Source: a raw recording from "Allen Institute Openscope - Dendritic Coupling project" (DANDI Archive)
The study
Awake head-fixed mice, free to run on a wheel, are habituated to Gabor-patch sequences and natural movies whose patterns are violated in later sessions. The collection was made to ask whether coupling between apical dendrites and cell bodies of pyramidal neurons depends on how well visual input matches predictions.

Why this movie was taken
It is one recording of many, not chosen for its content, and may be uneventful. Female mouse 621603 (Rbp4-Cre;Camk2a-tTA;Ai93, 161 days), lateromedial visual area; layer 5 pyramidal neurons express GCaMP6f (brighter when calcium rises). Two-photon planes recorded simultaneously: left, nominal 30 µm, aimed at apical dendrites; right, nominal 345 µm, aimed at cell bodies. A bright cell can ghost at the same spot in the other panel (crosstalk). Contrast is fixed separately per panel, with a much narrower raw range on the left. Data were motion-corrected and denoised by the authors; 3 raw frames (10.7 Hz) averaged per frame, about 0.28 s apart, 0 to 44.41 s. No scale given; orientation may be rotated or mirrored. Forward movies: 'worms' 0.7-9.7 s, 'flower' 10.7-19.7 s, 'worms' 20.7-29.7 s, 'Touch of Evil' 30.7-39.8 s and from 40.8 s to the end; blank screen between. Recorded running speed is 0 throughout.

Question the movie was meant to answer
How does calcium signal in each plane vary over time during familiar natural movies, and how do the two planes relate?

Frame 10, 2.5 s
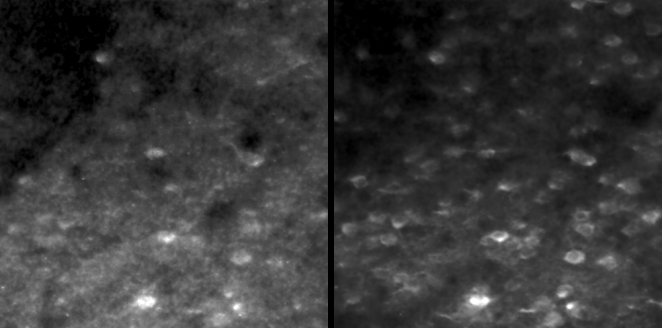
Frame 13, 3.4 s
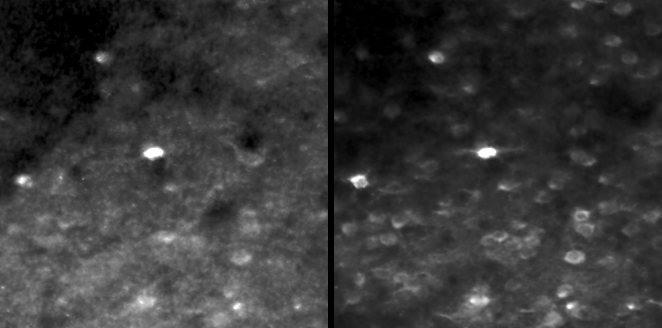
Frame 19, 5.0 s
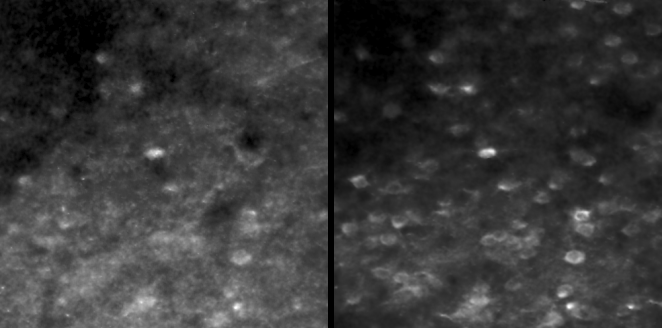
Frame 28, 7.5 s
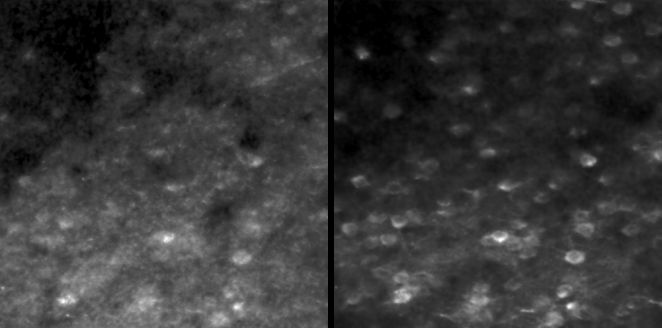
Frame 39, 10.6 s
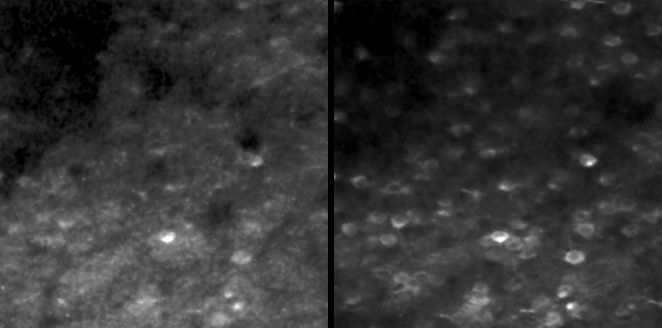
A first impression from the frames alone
One layer 5 soma starts to brighten in the blank and peaks about half a second into the next movie, at four of five onsets. Seen: the soma rises at about 0.6, 9.8, 20.1 and 39.7-39.9 s, at or before movie onset. Its high points fall at 1.1-1.7, 11.2, 20.9-21.5 and 41.3-41.6 s, roughly 0.2-1.0 s after the onsets at 0.7, 10.7, 20.7 and 40.8 s. The notes used the early rise to rule out onset triggering, but the peak still falls at a consistent phase. It is missing at the 30.7 s onset. Inference: this could be an anticipatory ramp toward an expected movie with added onset drive, or a slow internal rhythm near 10 s. Anticipation would be notable in a prediction study. Clipped brightness and averaging limit the peak timing.

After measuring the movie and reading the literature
Neuron brightens between movies; cause undecided
One mouse visual-cortex neuron brightened around the end of one movie and peaked just after the next began in four of five cases, but this short recording cannot tell separate responses to the end and the start from a single build-up.

First, what failed. The test that should separate anticipation from responses to movie edges does not: over ten frames per transition, a single accelerating ramp fits as well as or slightly better than an offset pulse plus an onset pulse. The cell's rise at onset also fails a shifted-window test, and no region of 90 here passes both edge tests. The clip has no jittered or omitted movie, no constant gray screen and no pupil record.

What is seen is solid. One layer 5 soma in area LM peaks 0.2-0.7 s after 4 of 5 movie onsets, measured on pixels that never clip, and is more regular on the 10.04 s cycle than the best of 90 regions in 95% of shuffles. In 3 of 4 visible transitions the rise starts close to the recorded end of the previous movie, slows before the next, and steepens after it begins. In the fourth there is only a weak blip before onset. The cell also has an event about 7 s into 3 of 4 complete movies, missing in the same cycle.

I still lean, at about one in two, to separate responses to the movie's end and the next start, fused by a calcium decay of 0.5-0.7 s. The offset rise beats its null, as it does in 15 of 90 regions here against 6/90 and 4/90 in Gabor clips, but the other movies give 7/83, 1/74 and 1/32, so I claim this for one cell in one clip only. A ramp, about one in four, remains open; it would have to continue past onset, so it would not be purely anticipatory. Changing state or gaze could explain the failed cycle, which a second cell (r=0.75) shares.

An internal 10 s rhythm is unlikely: the same soma in a Gabor session fires twice in 44 s and neither Gabor clip shows the cycle. That control is short and 13 days later.

Three-frame averaging and the authors' denoising blur edges by a few tenths of a second. They cannot create the peaks, but they could create the small pre-offset slope and help hide the difference between ramp and pulses.

A side result: responses are no more alike within a title than between titles in 4 of 4 clips, and 6 of 74 cells in mouse 655580 fire about 7 s into 5 of 5 movies. Shared content or wrong titles is the likelier cause.

The nearest paper opened, PMC10849505, reports V1 cells active after gray onset and others ramping through gray before any training. What is left as new is one layer 5 LM example.

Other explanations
1. Ramp of drive, anticipatory or relaxing after the movie, about 0.25. For: fits at least as well in 3 of 4 transitions in most settings; fitted start 0.2-0.8 s before offset; small pre-offset slope. Against: fitted end is 0.5-0.9 s after onset, so it is not purely anticipatory; slope dips before onset in 3 of 3. Test needed: jittered or omitted onsets; the clip has none.
2. State or gaze tied to the schedule, about 0.15. For: failure of a whole cycle, together with cell (254,160), r=0.75, silent about 23-37 s. Running is 0; pupil and gaze unavailable.
3. Internal rhythm near 10 s, about 0.05. For: best period 10.0 s, which is also the stimulus period. Against: same soma and 2 of 2 Gabor clips show none. Weak control: 44 s, 13 days later, other stimulus, no constant gray screen.
4. Bleed, motion, display, about 0.02 as cause of the peaks. Averaging and denoising may account for the pre-offset slope and blur ramp and pulse alike. About 0.03 other.

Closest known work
Nearest: PMC10849505 (opened, selected passages): V1 L2/3 cells active about 300 ms after gray onset, and others ramping to the end of an 800 ms gray, present before training. Same: activity in a short predictable blank. Differs: layer, area, gratings, separate populations.
PMC13496207 (opened, selected passages): prestimulus ramping in passive mice attributed to relaxation after the stimulus, not prediction; layer 2/3 only, and it says layer 5 is not ruled out.
PMC12094227 (opened, selected passages): visual firing ramps from the preceding offset through omissions; task, not movies.
PMC10192216 (opened, selected passages): onset and offset transients as ROI means in sister data.
PMC8397750 (opened, selected passages): timed episodes with unstable gain in repeated movies.
Left as new: only one LM layer 5 example in five transitions.

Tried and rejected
Claim withdrawn: that the two-step shape rules out anticipation. Model comparison does not separate them. Claim withdrawn: that other ROIs share the offset-plus-onset pattern; 0/90, 0/83, 0/74, 0/32 do, and (191,154) in 662470 fails the onset test. Onset locking of this cell was not significant. Clipping rejected as source of peak timing; neighbour bleed rejected as main source of the 30.4 s blip. ROI count at a fixed phase in 4 of 5 trials dropped: the noisiest clip scored highest, 17/32. A check stopped on a library error and was redone. Could not be run: jittered or omitted onsets, constant gray screen, pupil/gaze, undenoised full-session trace, stimulus files.

